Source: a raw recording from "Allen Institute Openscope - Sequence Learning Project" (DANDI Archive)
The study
Head-fixed mice on a running wheel passively watch three 2 s greyscale natural movie clips (A, B, C). Random-order sessions come before and after training on the fixed order A-B-C. Several visual cortical areas are imaged to ask whether neurons come to predict a learned sequence, and whether this is common to several areas.

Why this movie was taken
It is one excerpt of many, not chosen for its content, from a random-order session after 3 recorded training sessions, 62 min in. Awake female mouse 688425, 149 days old, Cux2-CreERT2;Camk2a-tTA;Ai93, has GCaMP6f in upper-layer excitatory neurons (brighter when a cell fires). Two-photon, posteromedial visual cortex (PM), 275 µm deep. Left: fluorescence. Right: same field as dF/F against each pixel's clip median, 0 to +54%; flickering speckle is noise. 142 frames, about 0.42 s apart (4 raw frames averaged), 0 to 59.32 s; 1.17 µm pixels; motion-corrected, cropped, smoothed. Onsets (s): B -1.2, C 0.8, grey 2.8, B 4.8, grey 6.8, B 8.8, 10.8, 12.8, 14.8, grey 16.8, A 18.8, B 20.8, grey 22.8, C 24.8, grey 26.8, B 28.8, A 30.8, grey 32.8, C 34.9, grey 36.9, B 38.9, 40.9, 42.9, grey 44.9, A 46.9, grey 48.9, A 50.9, C 52.9, A 54.9, B 56.9, C 58.9. Running: 7-22 cm/s (3 s means), slowest at 33-36 s.

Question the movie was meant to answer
Which cells in this field change brightness, when, and does this relate to clip, grey screen or running?

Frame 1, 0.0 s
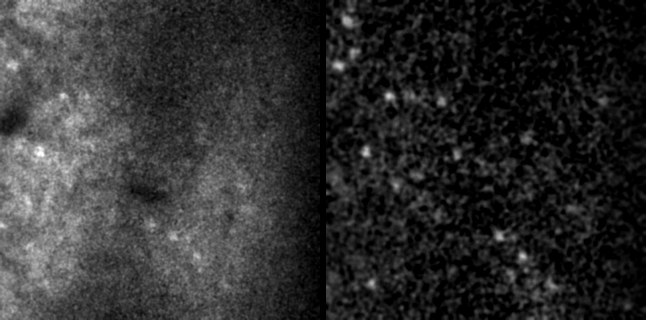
This is a patch of posteromedial visual cortex (PM), a higher visual area that receives input from primary visual cortex, imaged near the border of layers 2/3 and 4 by the Allen Institute's depth convention (PMC10560757). Its Cux2-lineage excitatory neurons carry GCaMP6f. When such a neuron fires, calcium enters through voltage-gated channels and the indicator brightens within tens to hundreds of milliseconds, then fades over several hundred, so each 0.42 s frame blurs together recent spikes. Single spikes often go undetected in this mouse line (PMC8060029), so lit cells probably mark bursts. Inhibitory cells are unlabelled and go unseen. The diffuse glow is mostly neuropil, the mesh of labelled dendrites and axons. The dark gaps are probably blood vessels, and shadows from vessels nearer the surface may explain the dim bands.

The experiment asks whether these cells follow particular clips, grey screen or running, and ultimately whether they come to predict a learned order. In this session the order is random.

The mouse is running and is 1.2 s into clip B. About a dozen scattered, soma-sized spots stand above their own medians, several in the half of the field with brighter neuropil and a few in a loose diagonal row in the lower half. The neuropil is raised too, so many unseen inputs are probably active along with these few cells. Such sparse somatic firing is typical of upper-layer cortex. The cells may be answering B, but running or spontaneous activity, or residual calcium from earlier spikes, would look the same in one frame; the later B repeats will test this.

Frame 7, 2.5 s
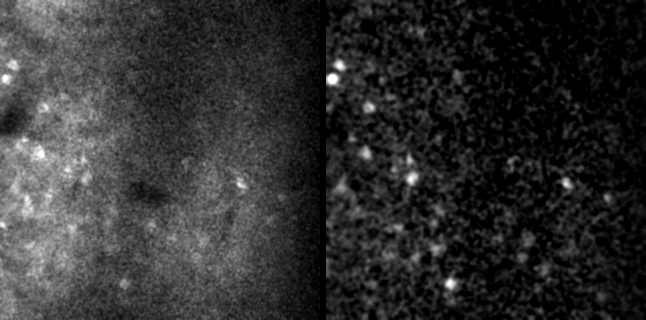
The neuropil dips as the screen switches from B to C, then climbs through C to its highest level so far at 2.5 s, while individual neurons take brief turns above it. The shared rise probably reflects growing input as the clip proceeds.

One neuron below and beside the left-hand vessel brightens strongly by 0.4 s, stays high to 1.3 s, sinks to about half by 1.7 s and partly recovers by 2.5 s, probably a long burst followed by weaker firing. It began late in clip B, so the switch to C at 0.8 s cannot have triggered it. Two adjacent mid-field cells light up with it at 0.4 s.

About 0.5 s into C, a neuron above it and an elongated profile below it, perhaps a dendrite or an obliquely cut cell, light up and then fade by 2.1 s. By 2.5 s other cells dominate, including two neighbours at the edge above the vessel and one low in the field. Such staggered timing would fit cells tuned to different moments of the clip, but one pass cannot separate that from spontaneous firing.

Two cells of the diagonal row, active during B, dim and return by 1.7 s during C, so they are not exclusive to B.

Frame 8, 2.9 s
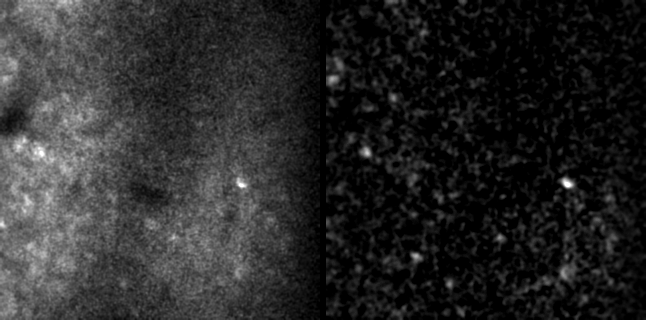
The shared activity begins to subside as the screen turns grey at 2.8 s: the neuropil drops and several neurons active late in clip C quiet together. The neuron at the edge just above the left-hand vessel falls by about half, a strong cell in the brighter neuropil nearly vanishes, and the low cell weakens. Losing so much signal within one 0.42 s step suggests that firing stopped and calcium cleared quickly.

The drop is not uniform. The neuron below and beside the vessel holds its signal, and an isolated cell on the far side of the field brightens further. That makes a shared focus shift less likely, though the mouse is running and brain movement in depth could still dim some cells. The brightening cell was already lit at 2.5 s, so grey onset did not start its activity.

Loss of visual drive could explain the quieting, but the frame barely postdates the switch, so bursts ending on their own fit too. Later grey periods will test this.

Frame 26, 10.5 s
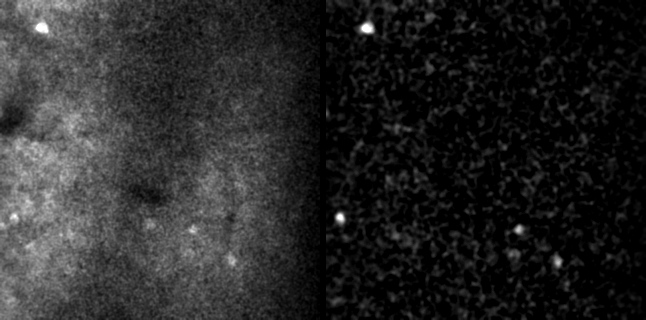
The tissue now follows the screen: the neuropil sinks to its lowest levels within a second or so of each grey screen and climbs again through each B, and a few neurons recur with the screen state. Neuropil pools many axons and dendrites, and in primary visual cortex it responds more reliably than single cells (PMC5519560). Less screen-light leakage in grey would look similar.

A neuron at the top of the brighter neuropil is strongly lit 1.5 to 1.9 s into one B and 1.3 to 1.7 s into the next, but dark between, as expected of a cell tuned to the clip's late scenes. Its two bright companions in the first of these B clips stay silent now. One of them, at the top of the dim band, had been active from 0.6 s to the end of that clip. Responses therefore vary between repeats, or theirs were spontaneous.

Grey does not simply silence the tissue. A neuron just below the left-hand vessel and one farther below it are active in both grey periods. The first is still lit 0.4 s into B at 9.3 s and dark by 9.7 s.

A lower neuron bright at 8.0 s stays bright into B and is now fading, so B onset did not start it. Two repeats cannot exclude coincidence or running.

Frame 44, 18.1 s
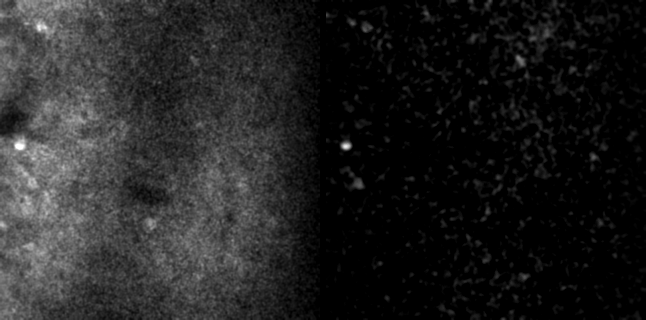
The neuron just below the left-hand vessel gives the strongest link to grey so far: it is silent through three successive B clips and at grey onset (16.8 s), begins to brighten 0.4 s into grey and is bright at 1.3 s, in the same place as during both earlier grey screens with B after them. Its firing probably follows the clip's end with a delay, perhaps through release from suppression. Running remains a possible influence.

The neuron at the top of the brighter neuropil keeps its late-B timing across four back-to-back B clips. After its strong burst in the first it is lit 1.8 s into the second, 1.9 s into the third and 1.6 s into the fourth, more weakly each time. That makes chance less likely and fits adaptation, or simply variable firing. An immediate neighbour brightens at 10.9 s and again 0.4 s into grey, so the two are easily confused. A neuron well below the vessel also fires 1.6 s into the last B, as it did 1.5 s into the B that began at 4.8 s.

Other cells follow their own course: a lower neuron stays lit from about 10.5 to 13.0 s, spanning clip restarts, while another near the top bursts at 14.3 s and has mostly faded by 15.6 s.

The background is low early in each repeat, as in grey, but rises again toward each clip's end, so it appears to follow moments within B.

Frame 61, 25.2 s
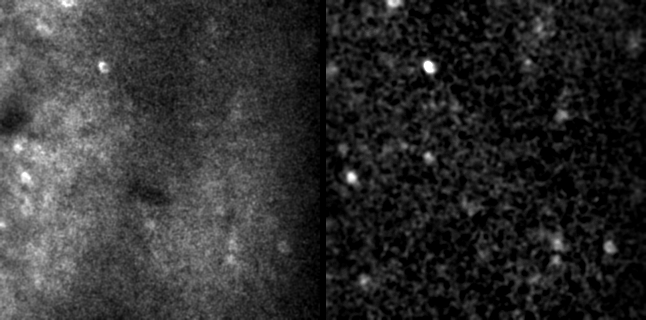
Clip C after grey evokes the broadest response yet: 0.4 s in, the neuropil rises sharply across the field and about a dozen cells are lit together. Shared input probably drives this volley, though arousal could do the same and screen-light leakage could lift the background. The edge neuron above the left-hand vessel, active in the first C, is weakly lit. Another, well below the vessel, is strong, but it also fired late in some B clips.

The grey-linked neuron just below the vessel fails its next test: it glows briefly at 23.1 s and is dark 1.2 s into this grey screen (24.0 s). Its grey response is therefore unreliable, or depends on internal state.

The neuron at the top of the brighter neuropil is strongly active from 1.0 to 1.8 s into A and 1.9 s into B, and weaker between. Firing late in two different clips argues against selectivity for B in this cell; shared image features or spontaneous bursts could explain it. The neuron at the top of the dim band returns weakly about 1.1 s into B, having last fired in the B that began at 4.8 s.

A lower neighbour of the top neuron is active in B, flares twice in grey, dims at C onset and peaks 0.4 s into C, so it is not tied to one stimulus.

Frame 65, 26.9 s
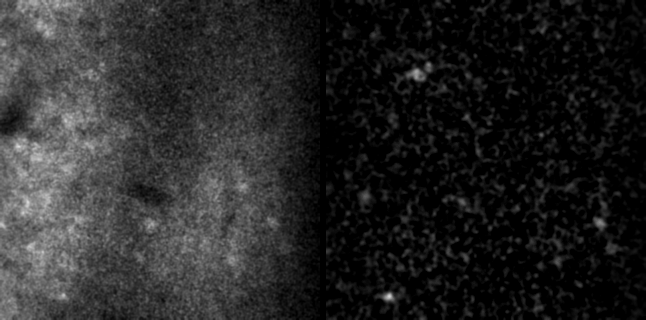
The synchronous firing at the start of C breaks up within half a second into a relay of brief single-cell bursts, while the neuropil falls only partway. It stays raised until the clip ends and sinks at grey. Thus C probably supplies sustained input on top of an onset volley, although changing scene luminance could contribute through light leakage.

By 25.7 s, the neuron well below the vessel is down to a trace. A neuron at the upper margin stays intense to 25.7 s and fades by 26.5 s. The strong neuron near the top dims more gradually, reaching near-background by 26.1 s, then glows weakly again.

A neuron near the far edge, already lit at C onset, fires for longer, staying lit until 26.1 s and fading by 26.5 s. Lower-field cells take over briefly at 26.1 s, and a neuron to the right of the vessel flares at 26.5 s. It is gone 0.1 s into grey, so probably fired only a few spikes. Much of the somatic quieting preceded grey, so loss of the clip cannot explain it. A low neuron is newly lit now, but too soon after the switch to call it a grey response.

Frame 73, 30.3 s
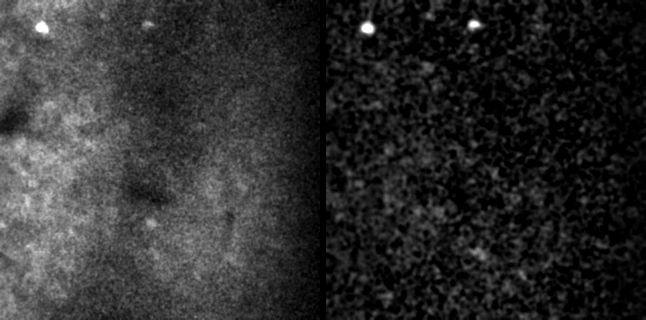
Clip B again drives a neuron at the top of the dim band, the clearest clip-linked firing so far. It is dark at B onset, strong 0.6 s in and still strong at 1.5 s, the same part of the clip as in the B that began at 4.8 s, with a weak return at 21.9 s in another B. It has been silent in A, C and settled grey, but also stayed quiet through the four B clips from 8.8 s, so its response varies or depends on state.

The neuron at the top of the brighter neuropil is intense 1.5 s in, as late in six earlier B clips, although A also drives it. The neuropil rises within 0.6 s of B and is highest at 1.5 s.

Through grey, cells keep taking short turns. The low cell from 26.9 s is dark by 27.3 s, so it has no sustained grey response. The smaller of two adjacent weakly lit profiles in the upper field flares 0.5 s into grey and is down to a trace by 28.2 s. Two distant neurons, one below the left-hand vessel and one in the far lower field, are strong by 28.6 s, before B starts. The far one is gone by 29.9 s, the other half faded. Spontaneous or running-linked firing fits, as do late grey responses. A diffuse patch active alongside them is probably an out-of-focus cell or local neuropil.

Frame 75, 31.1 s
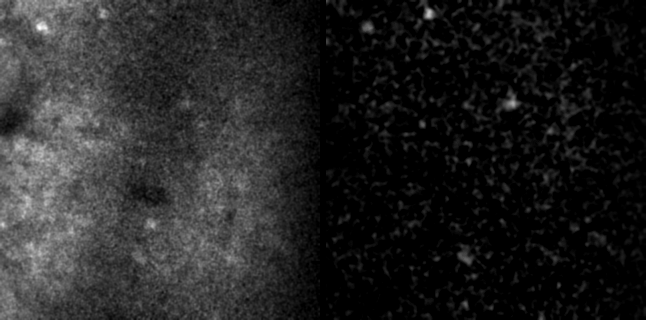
The burst late in clip B is already collapsing before the clip ends, and the switch to A recruits only a few cells. The neuron at the top of the brighter neuropil, my late-B candidate, falls from intense to moderate by 30.7 s and stays weakly lit at 31.1 s. Its top companion drops to a trace within one frame. Both probably stopped firing while B was still playing, so the switch at 30.8 s cannot explain it.

Two profiles close together low in the field and another toward the far edge brighten moderately at 30.7 s, and then fade. By 31.1 s, 0.3 s into A, a different neuron at the top and one in the upper middle of the field are lit, with a weaker profile beside the earlier low pair. Onset drive is possible, but one pass fits spontaneous turnover too.

The background sinks further, without the volley C evoked after grey. Coming straight from B, A may find its inputs already adapted, or A may simply drive this patch less.

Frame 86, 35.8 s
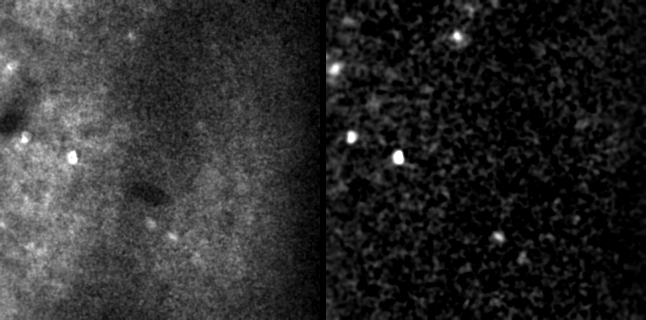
A second C after grey again raises the neuropil and recruits strong firing, supporting the idea that C supplies shared input. The edge neuron above the left-hand vessel gives the best match: weakly lit just before, it is strong 0.4 to 0.9 s into this C, was lit 0.4 s into the previous one, and was active through the first. It has otherwise been quiet since the opening B. A neuron just below and beside the vessel is strong 0.9 s into C, as it was 0.9 s into the first C but not the second. The most intense cell, farther from the vessel, was dark at onset and also fired in the first C.

The mouse is running at its slowest, so faster running is a poor explanation; arousal and image luminance remain possible. The earlier volley peaked at 0.4 s, while this background builds more gradually, so timing does not repeat cleanly.

Grey also holds bursts: two lower-field neurons are lit 0.9 s in. One is gone by C onset, while the other peaks about then and fades, so C did not start it. The grey-linked neuron appears only at the very end of grey and at C onset.

Just below the vessel, neighbouring profiles light up at different positions (32.0, 32.8, 34.9, 35.8 s), about 10 to 20 µm apart, so several cells lie there; the grey-linked neuron has kept its own place.

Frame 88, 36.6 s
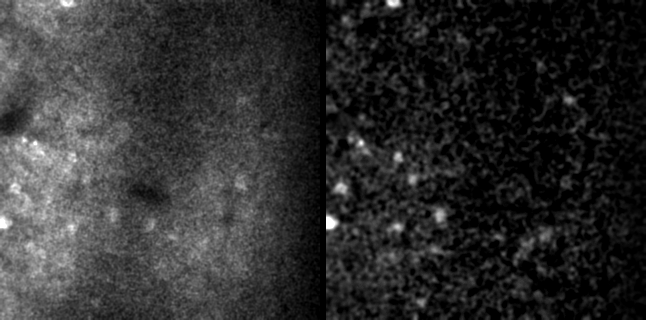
Still within clip C, much of the active set turns over while the neuropil rises to one of its highest levels, so late C scenes or internal activity, not a screen switch, must drive the change. The edge neuron above the left-hand vessel is down to a trace 1.3 s into C, and the upper-middle neuron dims. The most intense cell, below and beside the vessel, stays strong then and is only moderate by 1.7 s, as expected if its burst ended and calcium is clearing; its neighbour nearer the vessel fades with it.

A neuron at the upper margin and another at the edge well below the vessel become intense at 1.3 s and remain so. The first was also intense in the previous C, though earlier in the clip. By 1.7 s several moderately lit neighbours join, one ring-shaped, as when GCaMP fills cytoplasm around a nucleus. Two of them were also active 1.7 s into the first C, though not the second, so late scenes probably recruit part of this group. Running was slowest until about 36 s, so a change in running, or a small depth shift with it, could contribute.

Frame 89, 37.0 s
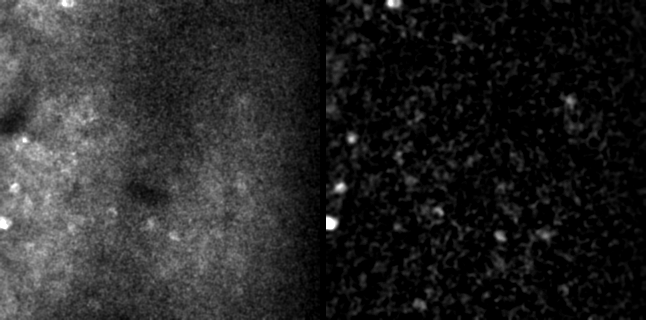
Moderately active neurons quiet together at the end of clip C, while the strongest cells carry across the switch to grey. The group recruited late in C, between the left-hand vessel and mid-field, falls to traces or weak remnants in one step, and the background drops with it, as at the end of the first C; at the second, much of the somatic quieting preceded grey. Grey is only about 0.1 s old, so these bursts may also have been ending anyway; lost neuropil drive or screen-light leakage could account for the background.

The intense neurons at the upper margin and at the edge well below the vessel stay bright, as does a smaller cell just above the latter, through continued firing or residual calcium.

Just below the vessel, one profile strengthens as its neighbour goes dark, as expected if these are separate cells. A lower mid-field neuron also brightens, too early to credit to grey.

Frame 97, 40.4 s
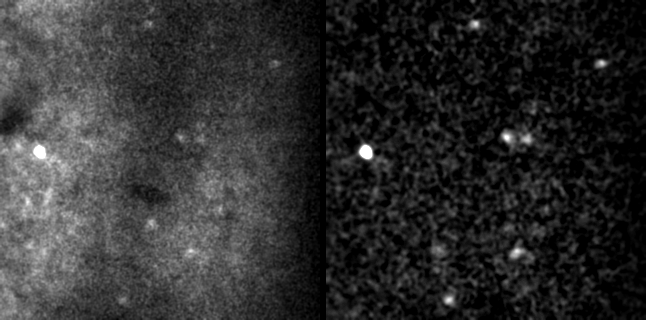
Late grey again brings firing just below the left-hand vessel. After the carry-over bursts from C shrink by 37.4 s, the grey-linked neuron is bright at 38.3 s, 1.4 s into grey, in the same place as before. It stays lit at 38.7 s, declines as B begins and is gone by 40.0 s. The dark result at 24.0 s therefore looks like a failed trial. A neuron near the upper margin follows a similar course; running remains possible.

At 39.1 s, 0.2 s into B, the background rises abruptly with hardly any cell bodies recruited, consistent with neuropil drive or screen-light leakage.

B then drives the neuron at the top of the dim band for the third strong time: it peaks 1.1 s in, within the part of the clip that drove it before. By 40.4 s, 1.5 s in, the neuron below and beside the vessel goes from weak to intense in one frame, along with a mid-field pair. These three cells lit up together 1.6 s into the B at the start of the recording, so late-B scenes probably drive them as a group. Most intervening B clips left them silent, so that drive is unreliable. The neuron at the top of the brighter neuropil stays dark, a failure in its own late-B pattern. The low cell lit now also fired in grey at 37.4 s, so it is not B-specific.

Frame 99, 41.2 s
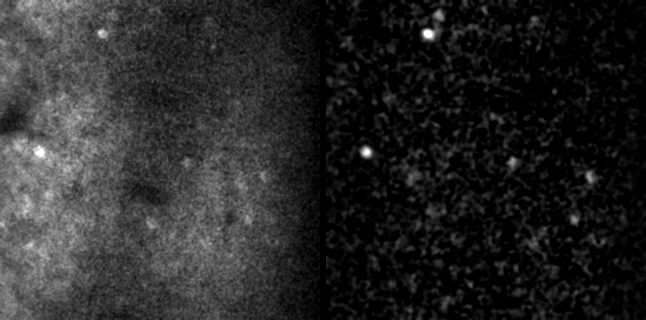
Most of the late-B group falls quiet before clip B ends, and the immediate restart of B at 40.9 s recruits a small, different set. By 40.8 s the neuron at the top of the dim band and the larger low profile have gone dark, while the mid-field pair, the far upper cell and the lowest cell weaken, some to traces. Three weak profiles, two of them below the left-hand vessel, appear only around that frame, probably reflecting a few spikes each. The intense neuron below and beside the vessel holds through 40.8 s, then shrinks across the restart, as expected if firing slowed and calcium began clearing.

By 41.2 s, 0.3 s into the repeat, a neuron near the top is strongly lit beside a weaker neighbour, with moderate cells mid-field and toward the far edge. It is the cell that burst at 14.3 s in another B and glowed in grey at about 34 s, not the one linked to late B, so it gives no evidence of clip tuning.

The background sinks from its late-B high rather than rising as it did when B followed grey. Early B scenes may drive the tissue less than late ones; adaptation or a smaller luminance step could also explain this.

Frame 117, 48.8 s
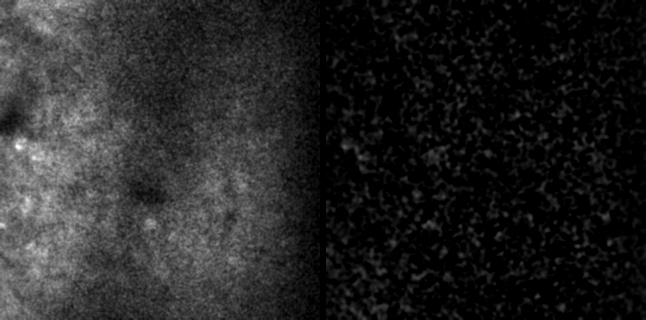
Late in clip A the tissue falls almost silent. No neuron stands clearly above its median 1.9 s in. The neuron at the top of the brighter neuropil did fire 1.1 s into this A, near where its firing rose in the first A, but its burst was short. Weak drive from A, low arousal or sparse spontaneous firing could explain the lull.

The repeated B gives a better match. The neuron below and beside the left-hand vessel is intense 1.6 s in, as it was 1.5 s into the preceding B, and the mid-field pair is lit at both times. It is fading early in the third B and dark by 0.9 s, when the neuron at the top of the dim band fires strongly instead, as in mid-B before; that cell was only weak in the second B. The neuron below and beside the vessel also fires 0.6 s into A, so late B is not its only trigger.

The grey-linked neuron just below the vessel is silent to the end of B, lit within the first frame of grey, intense throughout it against a low background, and near baseline 0.6 s into A. Grey onset or the clip's end probably starts its firing, and the next clip stops it. At 47.5 s the two neighbours are clearly separate, because only the one farther from the vessel is active.

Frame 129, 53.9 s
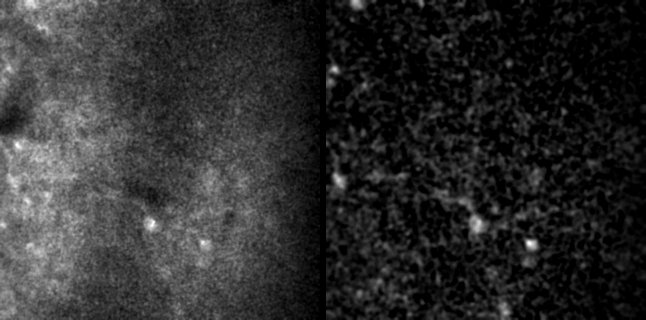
C again raises the neuropil across the field, and this time A came directly before, so C need not follow grey to recruit shared input. By 0.5 s in, the edge neuron above the left-hand vessel is strong, as at 0.4 s into each of the previous two C clips, which makes it the best C-linked cell. By 1.0 s it is fading, the background is high and scattered cells are active, including one at the upper margin and one at the edge well below the vessel. Neither lies where the intense pair lit up in the previous C, and that pair is quiet. Arousal or luminance could contribute to the shared rise.

Beside the mid-field gap, a soma that has glowed steadily since the start now brightens further with a thin process, probably its dendrite carrying calcium from back-propagating spikes.

Before C, grey again brings delayed firing just below the vessel: weak 0.7 s in, strong at 1.2 s and dark 0.4 s into A. Its neighbour below and beside the vessel is intense at that moment and nearly dark at 1.3 s. Having fired 0.6 s into the previous A too, this cell may answer early A as well as late B. The neuron at the top of the brighter neuropil bursts in grey and flickers on into A, where a neighbour joins it. Both are dark 0.1 s into C.

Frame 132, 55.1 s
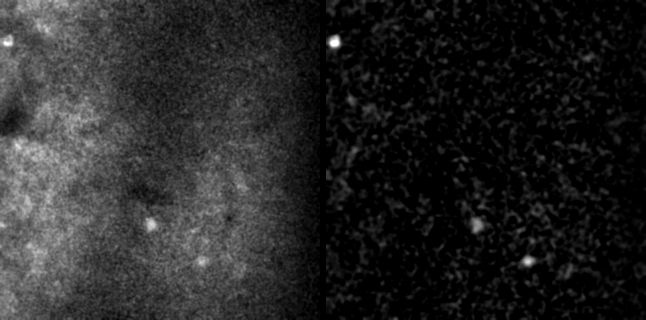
Activity late in clip C narrows to a few neurons, and the direct switch to A again brings no volley. The background is falling by 1.8 s into C and sinks further 0.2 s into A, as when A followed B; A appears to drive this patch little.

The soma beside the mid-field gap peaks 1.4 s into C, then dims across the switch, probably as firing slows and calcium clears. Its process had largely faded by that peak, so my dendrite reading is less secure: thin dendrites clear calcium faster, but the process may belong to another cell.

An edge neuron farther above the left-hand vessel goes from dark to intense 1.8 s into C and holds into A. It lies about 30 to 40 µm from the edge cells that fired in earlier C clips, and was silent late in those, so it adds no evidence for late-C tuning. The usual C-linked edge neuron has already faded, having fired early in the clip.

In a lower mid-field pair, the upper cell fires during C and goes dark; its lower neighbour strengthens just after A begins, perhaps too early to credit to A.

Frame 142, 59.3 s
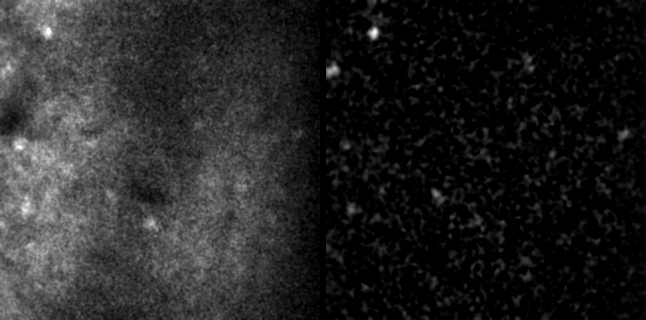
Clip A passes into B almost without somatic firing, then B and C each bring back some of their usual cells. The upper edge neuron is dark 1.1 s into A, so its burst did not become a sustained A response; the soma beside the mid-field gap fades to a trace by early B. Two other neurons fire briefly and are silent 0.3 s into B.

A neuron well below the left-hand vessel goes from dark at 1.2 s to intense at 1.6 s into B, then is nearly gone 0.4 s into C. It fired 1.5 to 1.6 s into three earlier B clips, once weakly, and 0.4 s into one C, so late-B scenes probably drive it on a minority of repeats. A low neuron fires with it, as it did more weakly in some of those same clips. The neurons below and beside the vessel and at the top of the dim band, both active in other B clips, stay silent.

C recruits the edge neuron just above the vessel, as in every C so far, and a top neuron strongly, without the earlier broad volley. This chance A-B-C run cannot test prediction. Across the excerpt, a few cells recur with B, C or grey but often fail, and any running effect is unresolved.

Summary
PM excitatory neurons near the border of layers 2/3 and 4 turn input from earlier visual areas, plus internal-state signals, into sparse spiking, which GCaMP6f reports as calcium. A few cells fire at a time, mostly in bursts of about 0.4 to 2 s, over a neuropil signal that follows the screen far more reliably than any single cell does.

The neuropil is high in every complete C, sinks in every grey screen, stays near the grey level in A, and often climbs toward the end of B. Somatic firing follows it loosely: C recruits most cells (25.2, 36.2, 53.9 s), while late A is almost silent at 48.8 s.

Neighbouring cells are easily confused. The neurons firing late in B at 40.4 and 58.5 s are different cells about 30 µm apart, and the edge cell at 55.1 s is not the one active in earlier C clips.

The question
Yes for clip and grey, in a few cells and on some repeats; running is unresolved.

B: a neuron at the top of the dim band fires between about 0.6 s and the end of B, strongly in the clips starting at 4.8, 28.8, 38.9 and 42.9 s and weakly at 20.8 and 40.9 s. Apart from brief decay into the next stimulus, it was silent otherwise, including six other B clips. Another, well below the left-hand vessel, fires 1.5 to 1.6 s into four B clips and once in C. A third, below and beside the vessel, is intense late in three B clips, but also fires 0.4 to 0.6 s into A twice. The neuron at the top of the brighter neuropil fires late in most B clips and in A.

C: the edge neuron above the vessel is lit 0.4 to 0.9 s into all five C clips, though also in the opening B.

Grey: the neuron just below the vessel is active over 0.9 s into six of nine grey screens, and shuts off within about a second of the next clip.

After allowing for the stimulus, the neuropil shows no relation to the 3 s running means, but this test is weak because the mouse never stopped. I chose these cells after seeing the data, so their links need independent repeats.

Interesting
1. The neuropil ranks the stimuli: later than 0.7 s after onset, recorded brightness is 3 to 5% above the clip median in C, 0 to 5% in B, and below it in A and grey. C also raises it after A (53.9 s), so a preceding grey is not needed. Vessels and dim tissue change only about a quarter as much as bright neuropil, so uniform light leakage can explain only a minor part. In the same field three days earlier, B and C again exceeded A and grey. Visual input pooled over many fibres probably explains this, and neuropil is known to be more reliable than somata in primary visual cortex (PMC5519560). Confidence is high for the ranking, moderate for the cause. Test: luminance-matched clips, pupil tracking and a shuttered-laser control.

2. The B neuron at the top of the dim band answers the same part of the clip, but only in half the repeats. At the matching place three days earlier, a cell fired in four of six B clips and in no other stimulus beyond decay from B. Timed but unreliable responses fit the episodic activity with variable gain seen in primary visual cortex (PMC8397750). Confidence is high for the B link, low for why it fails. Test: many repeats with running and pupil recorded.

3. The grey-linked neuron may be released from suppression when a clip ends, or may prefer uniform grey. A cell at the same place also fired late in four of eight grey screens three days earlier. Confidence is moderate for the link, low for mechanism. Test: vary grey duration and luminance, and record inhibitory cells.

4. The soma beside the mid-field gap is bright in raw fluorescence throughout, yet it fires strongly once, in C (53.9 to 55.1 s). It is therefore a functional, highly labelled neuron and not an inert filled cell. Confidence is high that it responds, low for why it is bright. Test: z-stacks for nuclear filling and targeted recording.

